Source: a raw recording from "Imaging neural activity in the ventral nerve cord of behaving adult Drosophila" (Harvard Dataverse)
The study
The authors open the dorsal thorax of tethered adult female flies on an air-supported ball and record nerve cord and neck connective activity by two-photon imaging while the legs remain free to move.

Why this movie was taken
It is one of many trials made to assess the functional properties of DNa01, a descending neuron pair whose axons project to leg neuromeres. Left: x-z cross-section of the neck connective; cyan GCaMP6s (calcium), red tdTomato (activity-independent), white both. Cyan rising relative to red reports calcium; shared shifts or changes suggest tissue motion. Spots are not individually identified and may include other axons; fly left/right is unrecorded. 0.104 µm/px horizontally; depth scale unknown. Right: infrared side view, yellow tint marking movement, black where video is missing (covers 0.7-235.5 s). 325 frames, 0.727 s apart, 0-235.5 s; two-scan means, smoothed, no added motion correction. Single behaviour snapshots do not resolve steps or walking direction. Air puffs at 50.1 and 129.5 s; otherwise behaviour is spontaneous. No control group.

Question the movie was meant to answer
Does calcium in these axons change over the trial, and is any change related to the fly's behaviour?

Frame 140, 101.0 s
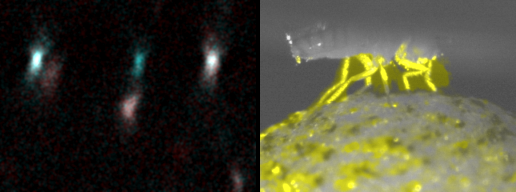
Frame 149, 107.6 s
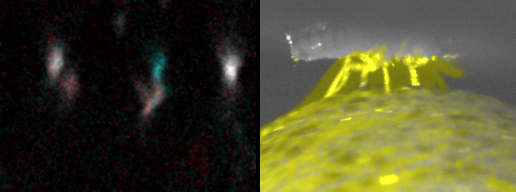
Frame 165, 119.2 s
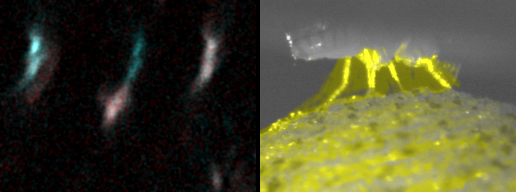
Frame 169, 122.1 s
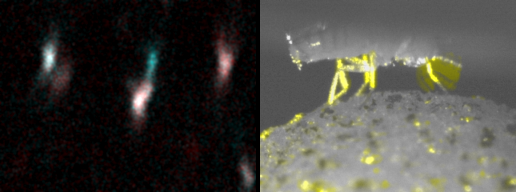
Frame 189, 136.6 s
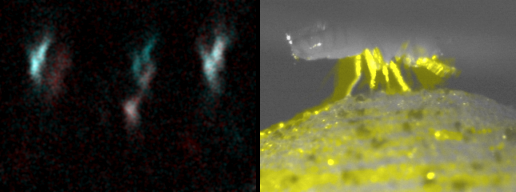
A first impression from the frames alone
The two outer axons reverse calcium dominance while the legs and ball keep moving. Seen: the pair's member leads at 93.8 s, the strong axon leads near 96-97 s, and the pair's member leads again by 101.0 s. A second reversal toward the strong axon runs from 140.3 to 143.9 s, and an earlier one falls near 68-70 s. The ratios move in opposite directions while the tissue shift is shared, so displacement or a fixed expression difference explains this poorly. Established: in identified DNa01, left-right differences follow steering. Inference: a shared movement drive carries an alternating one-sided command. Turning is not resolved here.

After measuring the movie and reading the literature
Paired nerve fibres swap lead during walking
In a tethered walking fly, two nerve fibres on opposite sides of the neck mostly brighten and dim together but now and then swap which is more active, which fits a neuron pair already reported to be lopsided during turns, although turning itself could not be measured here.

What this movie cannot show comes first: turning. Ball yaw is not in the images, and three attempts to infer it from streaks, tint and blur found no relation to the difference between the axons. Those measures were barely consistent from frame to frame and had no positive control, so they neither support nor refute steering.

What is seen is a change of balance between two outer axons, presumed to be the DNa01 pair. With linearised, background-subtracted GCaMP/tdTomato ratios, each scaled to its own range, left minus right goes from +0.29 to -0.53 between 93.8 and 96.7 s, and from +0.30 to -0.55 between 138.9 and 143.2 s, with the ball moving. An earlier swap, +0.25 to -0.63 by 69.8 s, includes a near-pause. Two of the reader's times need correction: 101 s is parity, and 140.3 s is already parity.

Noise is larger than a split-pixel estimate suggested, because the movie is smoothed. The frame-to-frame residual in motion is 0.10, so the right-axon leads are secure and the left-axon leads more modest. Tissue position, red brightness and mask area explain about 5% of the difference. Averaging two scans doubles the spots, but the difference is unrelated to displacement during motion. Clipping would weaken the right-axon lead.

The swaps are moderate and sit on a shared signal. In the main trial the ball moves throughout 7 of 15 swaps at a 0.25 threshold, but only 1 of 7 at 0.3, and in that one the ratios moved together. In continuous motion, same-direction changes outnumber opposite ones 44 to 10. The axons correlate at 0.70, and their sum, not their difference, follows ball motion. 'Opposite directions' holds for the two named events, not for the trial.

All three other movies, covering three flies in total with the main one, show either axon leading. Uninterrupted swaps at 0.25 were 2 of 11, 2 of 10 and, in fly 4, 15 of 17. Fly 4 is unusually reciprocal, but its spots are unidentified and geometry explains more there.

The nearest paper is the source itself. It reports that left and right DNa01 are not highly correlated, that both accompany forward walking, and that one-sided events accompany turns to that side. Later imaging in ten flies relates the right-left DNa01 difference to rotational velocity, and electrical recordings show low-gain steering. Steering is therefore the likely reading by analogy, not by measurement here. The finding is a single-trial example of the paper's own result; only the varying reciprocity across flies is left open, and archived ball yaw would test it.

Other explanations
1) Independent left and right activity not tied to steering (gait, load, posture, grooming): about 15%. For: yaw proxies null. Against: published yaw relation in the same line. Not excluded here.
2) One or both spots are other axons: about 5%. For: spots unidentified. Against: outer, bilateral, movement-linked in all three flies (inference).
3) Tissue motion, depth or two-scan averaging: about 3%. For: doubling is obvious, d has larger spread in motion. Against: R2 0.05, |d| unrelated to step or mask area in motion.
4) Display scaling, gamma or saturation: about 2%. Clipping opposes the right-axon lead; scaling each axon to its own range sets where d is zero, so 'dominance' is relative, but the direction of change is not affected.
Active reciprocal inhibition is a mechanism question within the best explanation. In fly 3 and fly 2 frame differences correlate positively (0.25, 0.26, 0.18, above or at the top of null ranges to 0.16-0.17), against it; passive indicator decay can explain the falling side.

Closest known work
Nearest: PMC6197219 (opened, passages), the source. Same line, preparation and axon pair; low left-right correlation and side-specific events tied to turns. Differs: event averages, not individual swaps. Nothing general is left as new.
PMC12778575 (opened, passages): right-left DNa01 calcium difference linearly related to rotational velocity, 10 flies. Same quantity, with yaw measured.
PMC12279373 (opened, passages): electrical recordings; DNa01 predicts low-gain steering; dual right-left recordings and the see-saw model concern DNa02, which is what differs.
PMC9605690 (opened, passages): DN population imaging, ipsilateral enrichment of turn-encoding axons; cites DNa01 asymmetry. Differs: population, pair not isolated.

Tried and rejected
Yaw from single snapshots: streak axis, tint near versus far from ball top, blur anisotropy. All null and all unvalidated; rejected as measurements. Motion, red brightness, mask area, threshold and clipping as causes: tested, not supported in the main movie. General antiphase: rejected for fly 3. Strong swaps throughout uninterrupted motion as a frequent event: rejected for the main movie (1 of 7 at |d|>0.3). The 0.010 pixel-noise estimate was replaced by the 0.100 frame-to-frame residual.

